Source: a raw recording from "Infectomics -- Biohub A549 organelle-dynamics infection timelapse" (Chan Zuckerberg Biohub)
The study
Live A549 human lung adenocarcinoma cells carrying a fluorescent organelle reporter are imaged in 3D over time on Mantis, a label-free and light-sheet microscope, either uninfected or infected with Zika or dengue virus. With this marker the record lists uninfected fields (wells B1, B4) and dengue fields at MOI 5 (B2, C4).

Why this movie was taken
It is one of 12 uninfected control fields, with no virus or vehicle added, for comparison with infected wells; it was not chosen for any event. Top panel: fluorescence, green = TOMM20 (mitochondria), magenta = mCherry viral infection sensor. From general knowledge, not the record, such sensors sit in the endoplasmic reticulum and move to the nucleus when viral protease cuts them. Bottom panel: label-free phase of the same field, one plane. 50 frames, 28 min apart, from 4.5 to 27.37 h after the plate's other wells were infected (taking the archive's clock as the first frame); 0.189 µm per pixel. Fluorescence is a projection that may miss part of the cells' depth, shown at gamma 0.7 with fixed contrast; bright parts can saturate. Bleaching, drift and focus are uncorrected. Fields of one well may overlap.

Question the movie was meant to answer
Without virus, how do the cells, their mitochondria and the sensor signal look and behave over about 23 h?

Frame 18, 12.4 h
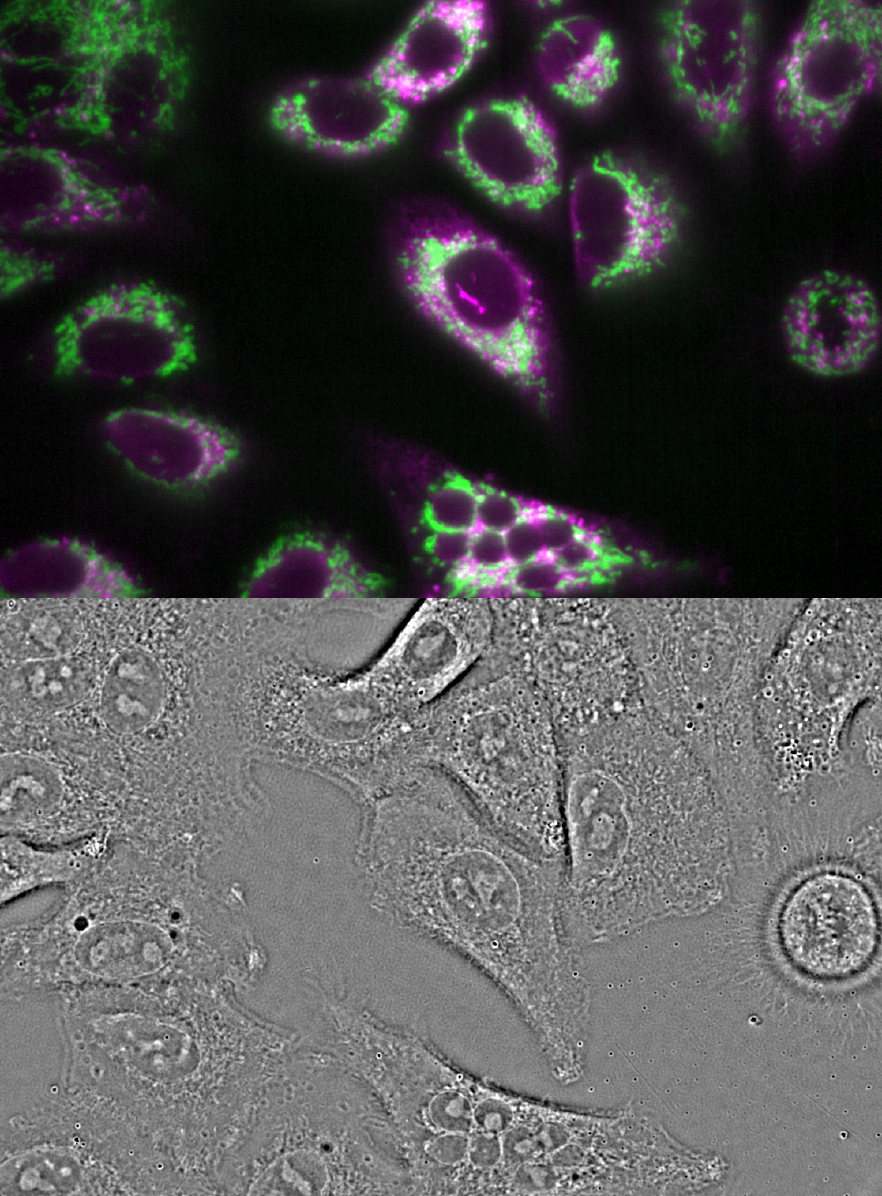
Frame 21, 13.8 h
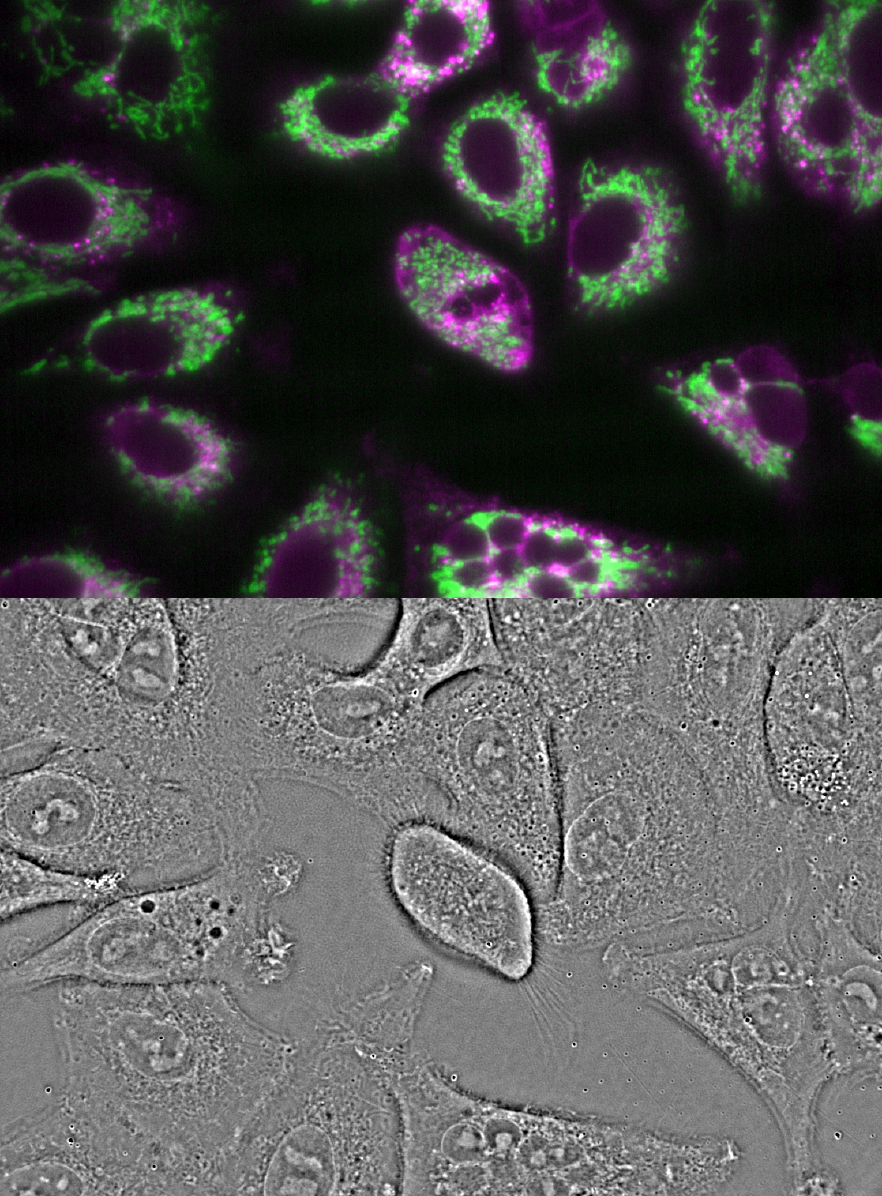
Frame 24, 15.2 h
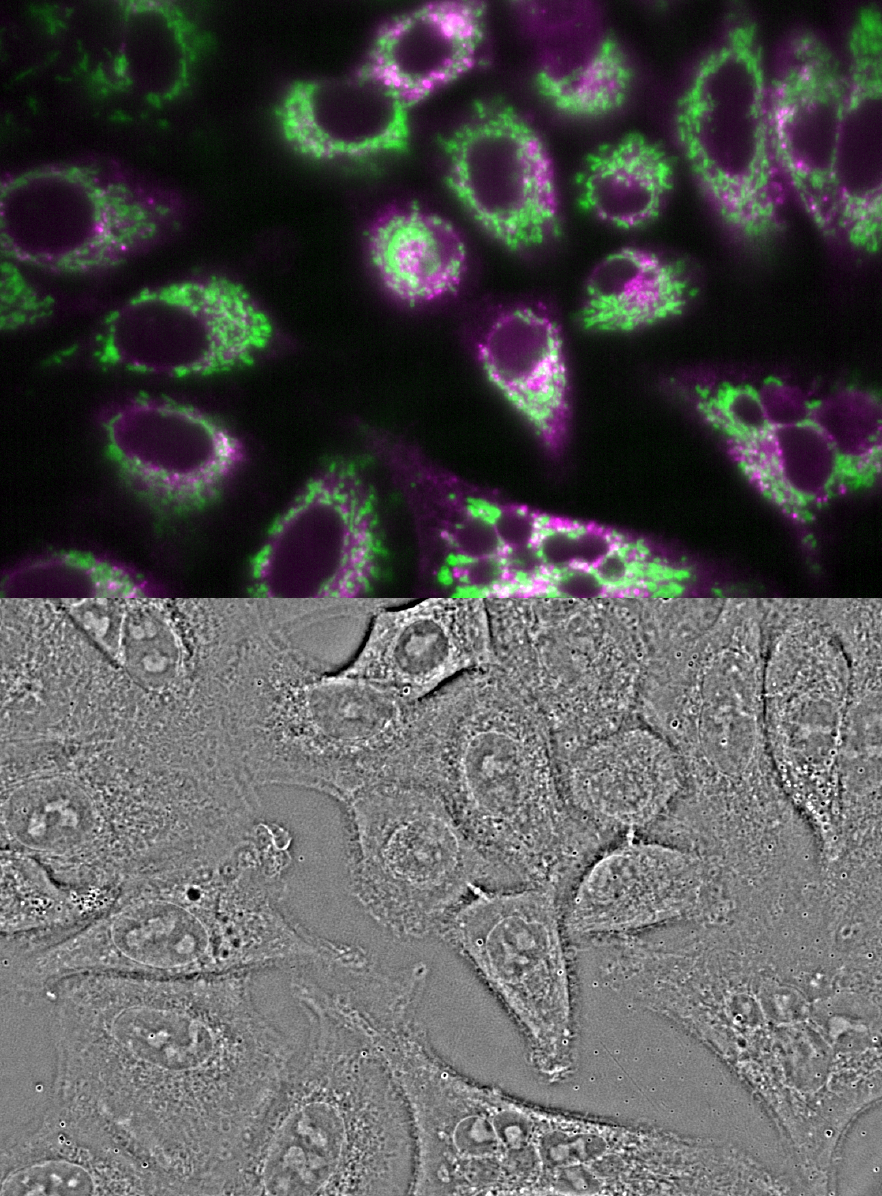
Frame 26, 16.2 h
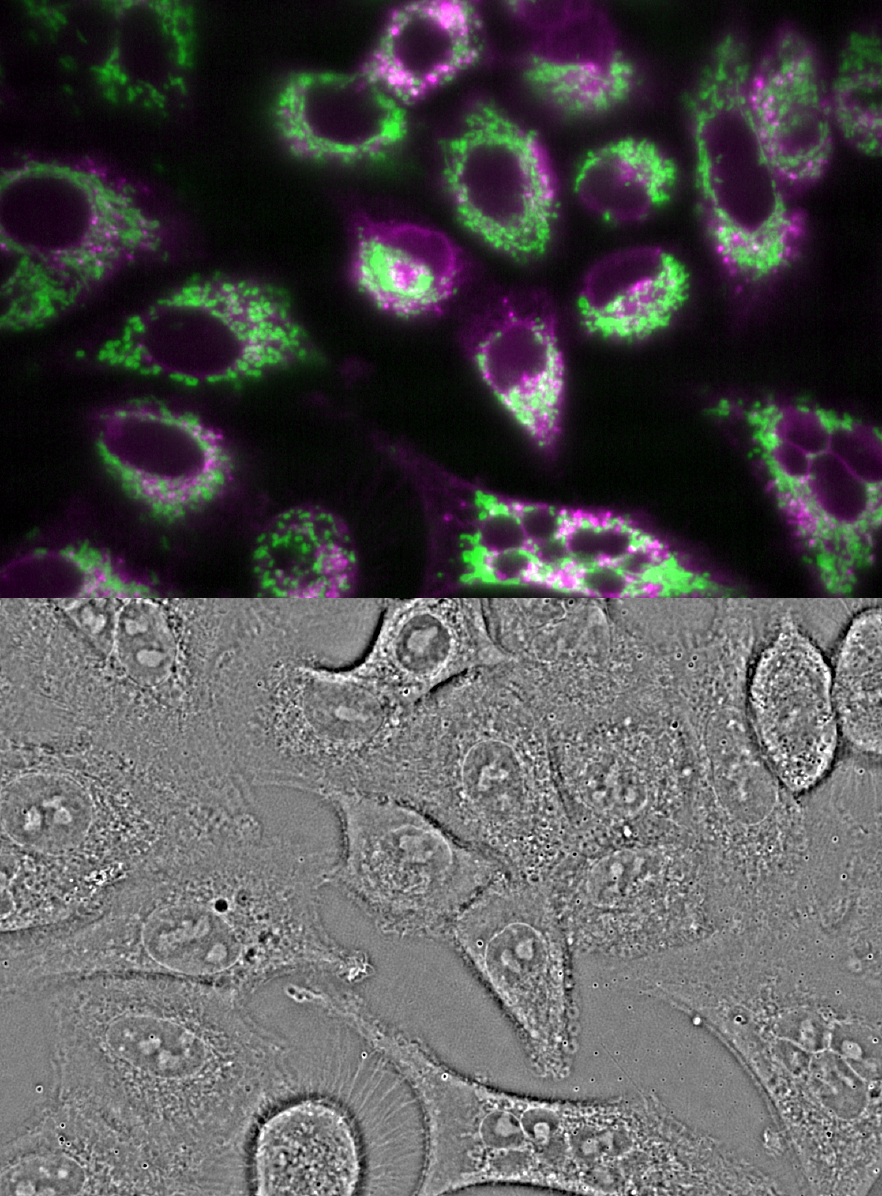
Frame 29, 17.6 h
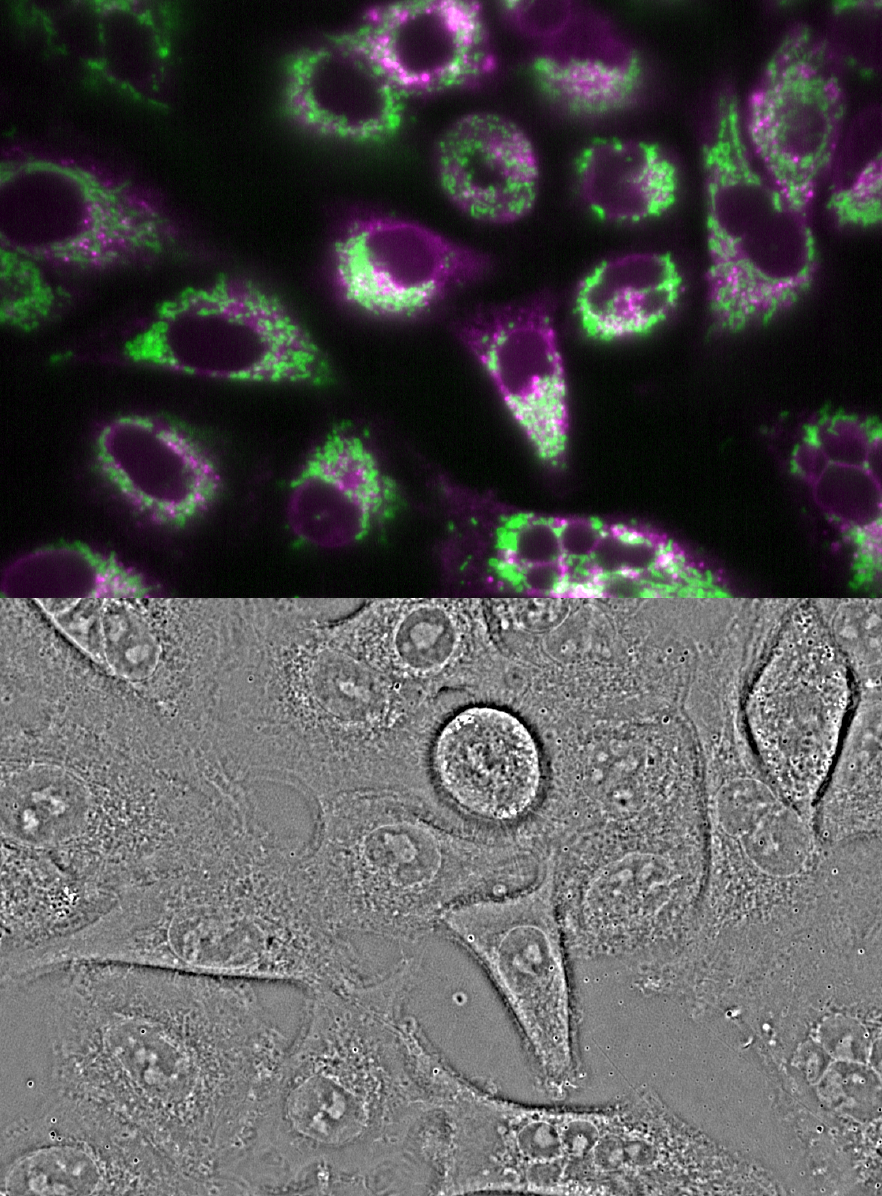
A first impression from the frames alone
A division that cleaves and then appears to undo itself, leaving one multinucleated cell. Seen: a sphere at 12.4 h becomes two blebbing bodies joined by branched strands at 12.9 h. One daughter re-forms several unequal nuclear compartments. Later all the nuclei sit in one cluster with mitochondria threaded between them and no visible border. Inference: chromosomes missegregated and the furrow regressed. This would show multinucleation arising in an untreated control, so multinucleation in infected wells could not be credited to virus alone. Shared cytoplasm is not proven, and part of the cell leaves the field.

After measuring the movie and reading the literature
A dividing lung cancer cell seems to rejoin itself
In an untreated control culture, one lung cancer cell with a single visible nucleus pinched into two, and within about two hours the halves came back together so that at least four unequal nuclei lay side by side, probably in one cell, although no membrane marker was available to prove it.

What is missing comes first: no membrane or DNA label and no 3D stack were available, so shared cytoplasm and chromosome missegregation could not be tested, and the only border test to hand, a dark line in phase, missed pairs known to be separate.

What is seen is one event, among about six divisions in this movie with both daughters mostly in view (counted by eye). A cell near the right edge shows one nucleus in the 13 early frames viewed. It rounds at 12.4 h and is two bodies joined by blebs and strands at 12.9 h. At 13.4 h an open gap separates them, capped by a midbody-like rod, so the furrow ingressed. The left daughter re-forms three unequal nuclear compartments, about 60, 41-58 and 15 µm2. At 13.8 h the right nucleus is drawn to a point, and a thin sensor-positive strand links it to the left nuclei.

The daughters then return. The gap between their nuclei falls from roughly 12.5 µm at frame 22 to 1.3 µm at frame 26, while mitochondria enter the gap and appear as one mass. The final boundary is no thicker than those inside the left daughter (2.3-2.5 µm). The one closely placed normal sister pair stayed at 3.6 µm or more. The fluorescence is a projection and could make cells at different depths seem to merge, but the nuclei also abut in the single phase plane. Much of the right half leaves the field after about frame 28, so later separation is not excluded.

Late cytokinesis failure is the best explanation, about 75%; two pressed or overlapping sisters is the main rival, about 18%. A chromatin bridge as the cause is plausible and untested.

A second candidate, at the edge of another field of the same well, cleaves and then shows two nuclei in one outline. Its nuclear gap (3.6-4.0 µm) overlaps that of the normal pair, so it is weak support. The other four movies were sampled too coarsely for a rate. Cells with several nuclei are present from the first frame in control and dengue fields, so a control count would be needed before crediting multinucleation to virus.

The record has no paper. The nearest study opened shows the same sequence in chrysotile-treated cells, merging 3 h after a midbody formed, and a review describes furrow regression when chromatin bridges persist. Only the untreated A549 case is left as new; interest is low.

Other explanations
1. Two sisters that stayed separate and became tightly pressed or overlapped in depth (about 18%). For: no membrane label, projected fluorescence, cropped right cell, phase border test insensitive, one fair normal control pair. Against: sister nuclei as close as nuclei inside one daughter (1.3-1.9 against 2.3-2.5 µm), abutting also in the single phase plane.

2. Abscission finished, then fusion of the sisters (about 5%). For: strand faint by frame 22; 28 min sampling. Against: strand still present at frames 21-22; regression needs no extra event.

3. Mother already multinucleated, or an imaging artefact (about 2% together). Against: single nucleus in the 13 earlier frames viewed; two channels agree and neighbours move smoothly.

4. Phototoxicity or reporter expression as the cause of the failure: untestable here, and compatible with the main explanation. Cells with more than one nucleus exist from frame 1 in the main movie (supplied sheets), field_B_4_001001 and a dengue field, so some multinucleation predates imaging, by unknown routes.

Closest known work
PMC4891019 (opened): nearest. Time-lapse of chrysotile-treated cells: a mononucleated LC-HK2 cell divides, a midbody forms, and after 3 h the daughters fuse into one multinucleated cell; around 20% of RPE-1 and LC-HK2 mitoses regressed after 4-16 h in cytokinesis. Same: sequence and roughly the timescale. Different: fibre-treated, control mitoses described as normal, other cell lines. Left as new: only an untreated A549 example with mitochondrial and sensor labels.

PMC8699595 (opened): review; unresolved chromatin bridges can end in furrow regression and tetraploidy. Same mechanism as proposed here, where it is untested.

PMC12217976 (opened): DNA bridges, furrow regression and binucleated progeny; BLM-deficient cells under replication stress. Same outcome, induced.

Abstracts only, not opened: PMC5355243 (asbestos; binucleated intermediates from cytokinesis failure by live imaging) and PMC5438690 (more binucleated cells in tumour spheroids, with time-lapse).

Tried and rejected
Registering B4 fields to find the missing half of the cell: no consistent shift. Automatic nuclear area: failed on the mother at frame 16 and all other premitotic nuclei (7-49 µm2, impossible), so no ploidy or size claim. FWHM of the boundary: 0 at frame 21 and 1.1 µm at frame 22, when the nuclei were visibly apart, so it could not measure the gap and was replaced. Phase dark line as border test: finds thick borders but misses known-separate flat pairs, so not used as evidence for the focal cell. Flavivirus and cytokinesis search: nothing relevant among the results returned.

